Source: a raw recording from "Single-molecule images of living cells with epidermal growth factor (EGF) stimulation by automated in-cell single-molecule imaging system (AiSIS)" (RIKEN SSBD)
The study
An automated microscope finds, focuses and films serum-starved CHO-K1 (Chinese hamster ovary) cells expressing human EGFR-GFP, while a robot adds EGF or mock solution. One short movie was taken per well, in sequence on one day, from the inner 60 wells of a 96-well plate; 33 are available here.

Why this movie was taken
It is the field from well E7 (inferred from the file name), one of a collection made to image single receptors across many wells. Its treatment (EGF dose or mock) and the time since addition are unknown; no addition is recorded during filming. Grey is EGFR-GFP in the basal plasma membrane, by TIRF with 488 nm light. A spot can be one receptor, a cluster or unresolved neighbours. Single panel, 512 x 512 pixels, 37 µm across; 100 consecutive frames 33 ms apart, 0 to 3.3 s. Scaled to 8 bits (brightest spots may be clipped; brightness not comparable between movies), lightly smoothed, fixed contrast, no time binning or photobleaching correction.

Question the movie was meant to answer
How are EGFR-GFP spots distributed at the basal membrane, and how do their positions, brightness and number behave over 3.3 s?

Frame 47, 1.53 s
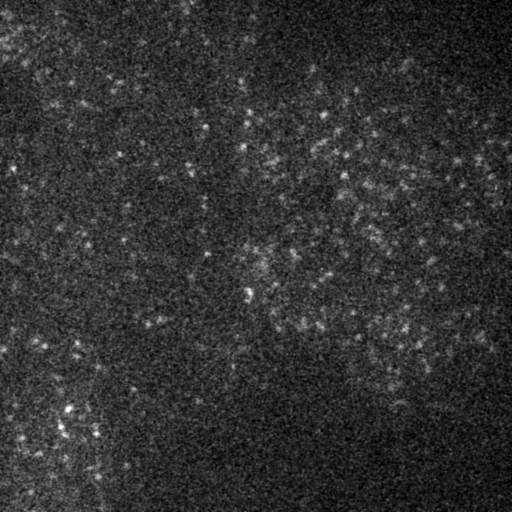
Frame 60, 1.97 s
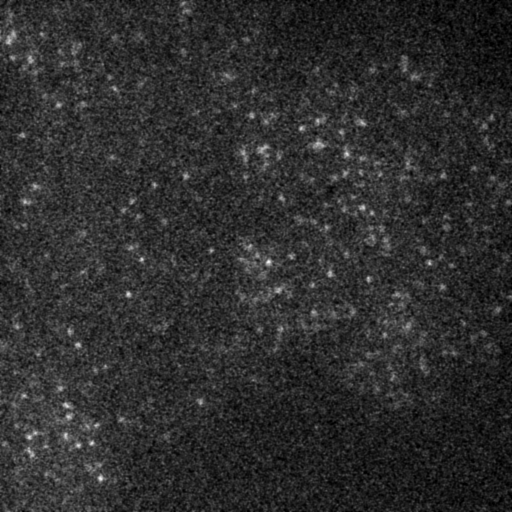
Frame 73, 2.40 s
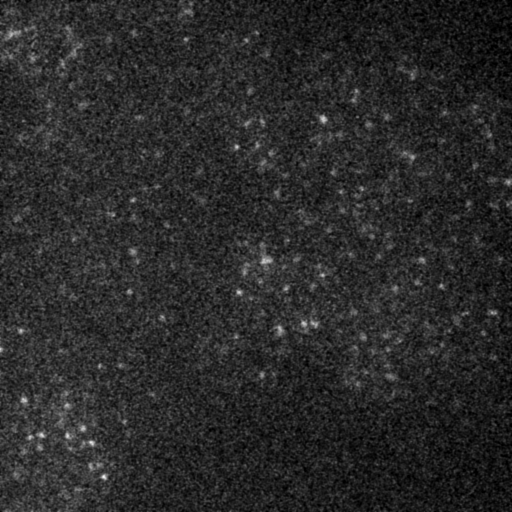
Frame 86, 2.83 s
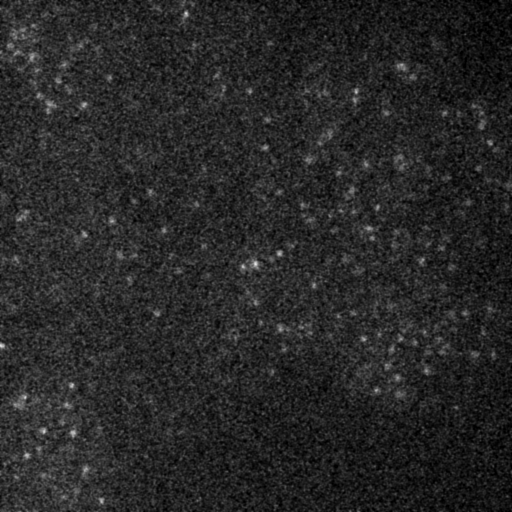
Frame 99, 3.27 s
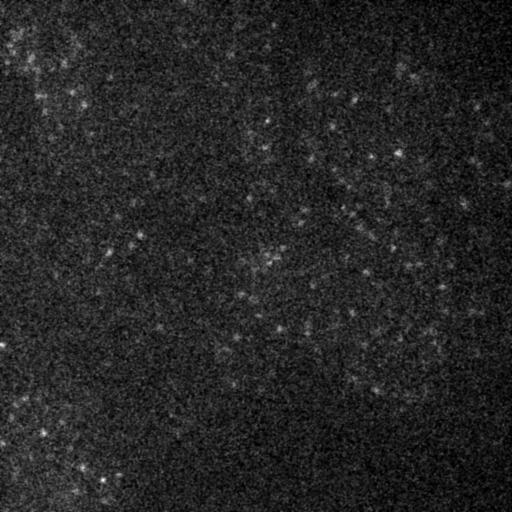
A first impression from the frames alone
A second diagonal receptor line reappears on the same axis about 1 s apart. Seen: EGFR forms a short diagonal streak here at 1.40-1.60 s and condenses into a bright patch by 1.77 s. From about 2.63 to 3.00 s separate spots again lie along nearly the same axis. The notes describe the patch and the spots but do not link them as one recurring line. The line leans the same way as the 2.5 µm diagonal leaving the broader patch. Known: single receptors at typical EGFR diffusion cannot draw such a line in one exposure. Inference: different receptors probably repopulate one fixed linear feature, such as a membrane fold, an actin-bounded corridor or a ridge pressed to the glass. The shared direction of the two lines would fit a common cytoskeletal orientation. Chance alignment in a crowd is less likely on recurrence but is not excluded.

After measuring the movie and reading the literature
Receptor line returns no more than chance predicts
In one cell, glowing growth-factor receptors lined up twice on the same short diagonal within about 1.5 seconds, but some two dozen other places in the same field show equally strong coincidences and about 26 are expected by chance, so no hidden structure is needed.

The test this claim needs most came out against it. If a fixed feature draws receptors back to one axis, returning lines should be commoner or stronger than chance. With immobile spots removed, 24 regions of this field recur at least as strongly as the reported site, against 26 expected when late frames are shifted relative to early ones. The other needed tests, a membrane or actin marker and a second cell, could not be run.

What was seen is real as geometry: 1 site, 1 cell, 2 episodes. A short diagonal streak appears around frame 39 and shrinks into a patch by frames 50-54 (1.63-1.77 s). From frame 79 to 91 (2.6-3.0 s) spots again lie on the same axis. Fitted centres agree within 0.1 pixel and angles are 51° and 50°; the early line is about 1.3 µm long and the late one about 2.8 µm. Drift, repeated frames and saturation do not explain this, and the late spots are visible in single frames, so averaging did not create them.

Each line is a long-lived spot near (319,143) plus two main moving tracks, different in the two episodes. The fixed spot helps to give both the same centre. Between episodes the axis is not preferred.

Several measurements favour a structure. At this site, chosen after looking, rotating tracks gives P of 0.006-0.008 and 0/3000 for the joint condition, and only 0.5% of density-matched sites match both counts. The faint signal between the late end spots is reached by 0.9-5% of comparable pairs. Steps are longer along than across the axis, 1.64 (1.10-2.39), although 7.6% of comparable corridors match that. The late signal may be a real short feature at one time; it does not show recurrence.

Other results go against a fixed ridge. The early streak turned by about 30° as it shrank. The second diagonal, said to share its direction, lies at 22-26°. The absence of a field-wide excess is not blindness: the rotation test found 46% of implanted two-track lines and 87% of three-track lines at P 0.01.

I favour chance alignment (about 75%), over a fixed fold or corridor (12%) or a moving tubule (10%). The mechanism is untested.

The source paper reports mobility states and 270 nm confinement, not lines. Apparent clustering caused by membrane folds is known (PMC11217499). A repopulated EGFR line was not found in the few searches made, but this movie does not establish one.

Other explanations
1. A fixed linear membrane feature (fold, ridge, actin-bounded corridor) repopulated by different receptors; about 12%.
- For: close overlap; local P 0.006-0.008; faint late signal between spots; different moving tracks in the two episodes.
- Against: recurrence no commoner or stronger than in shifted fields; no axis preference in frames 50-76; early line turned by about 30° and collapsed, not expected of a rigid ridge.

2. A moving tubule (endosome or filopodium-like process) near the glass in one episode, the other being unrelated; about 10%.
- For: the early streak bends, turns and shortens into a patch; the late signal between spots; PMC10170156 mentions directed EGFR movement along filopodia.
- Against: the early streak is followed as two spots converging on a fixed site, so a tubule is not required; no membrane marker.

3. One fast receptor smeared along the line in single exposures; under 2%.
- For: spots look spread along the axis in frames 86-87.
- Against: three spots coexist in frames 83-90; mean EGFR D of 0.05-0.11 µm²/s is far too slow for 2.8 µm in 33 ms (inference).

4. Drift, saturation, repeated frames, averaging or smoothing; under 1%. Drift at most 0.3 px, no duplicates, smoothing sigma only 0.8 px. The late spots are visible in single unaveraged frames.

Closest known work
Nearest opened: PMC11217499 (passages): folds and other topography make randomly placed membrane proteins look clustered (TfR, CD59, DiI). Same logic as the fold reading; not EGFR, no line recurring over seconds. What would be left as new is a repopulated EGFR line, which our own test does not support.
PMC6076334 (passages): same cells, label and microscope; mobility states and about 270 nm confinement, not micrometre-long lines.
PMC5500227 (passages): cortical actin hinders Kv channels; compartments, not lines; different protein.
PMC10170156 (passages): EGFR confinement in tetraspanin nanodomains; cites directed EGFR movement along filopodia.
PMC7443568 (not opened, abstract): topography and varied diffusion coefficients.
PMC2518865 (not opened, abstract): viral particles moving linearly along filopodia or retraction fibres.

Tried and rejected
- Oriented ridge filter: high rank here in raw images, largely lost when fixed spots were masked; the mask may also have removed part of the line, so not relied on.
- Raw orientation persistence across the field and 61% angle agreement at line-like sites: immobile spots probably counted in both windows.
- Local P values, including 0/3000 jointly: site and centre chosen after seeing the line; replaced by the field-wide shift test.
- 481-site grid: no excess, but its centres were not tuned to each line as ours was; a check searched every pixel.
- Single-frame on/off signal: varied between frames; replaced by pair comparisons. A check removed a midpoint spot only for our pair; a check treats all pairs alike and makes our signal look more unusual.
- Shared cytoskeletal direction: rejected.

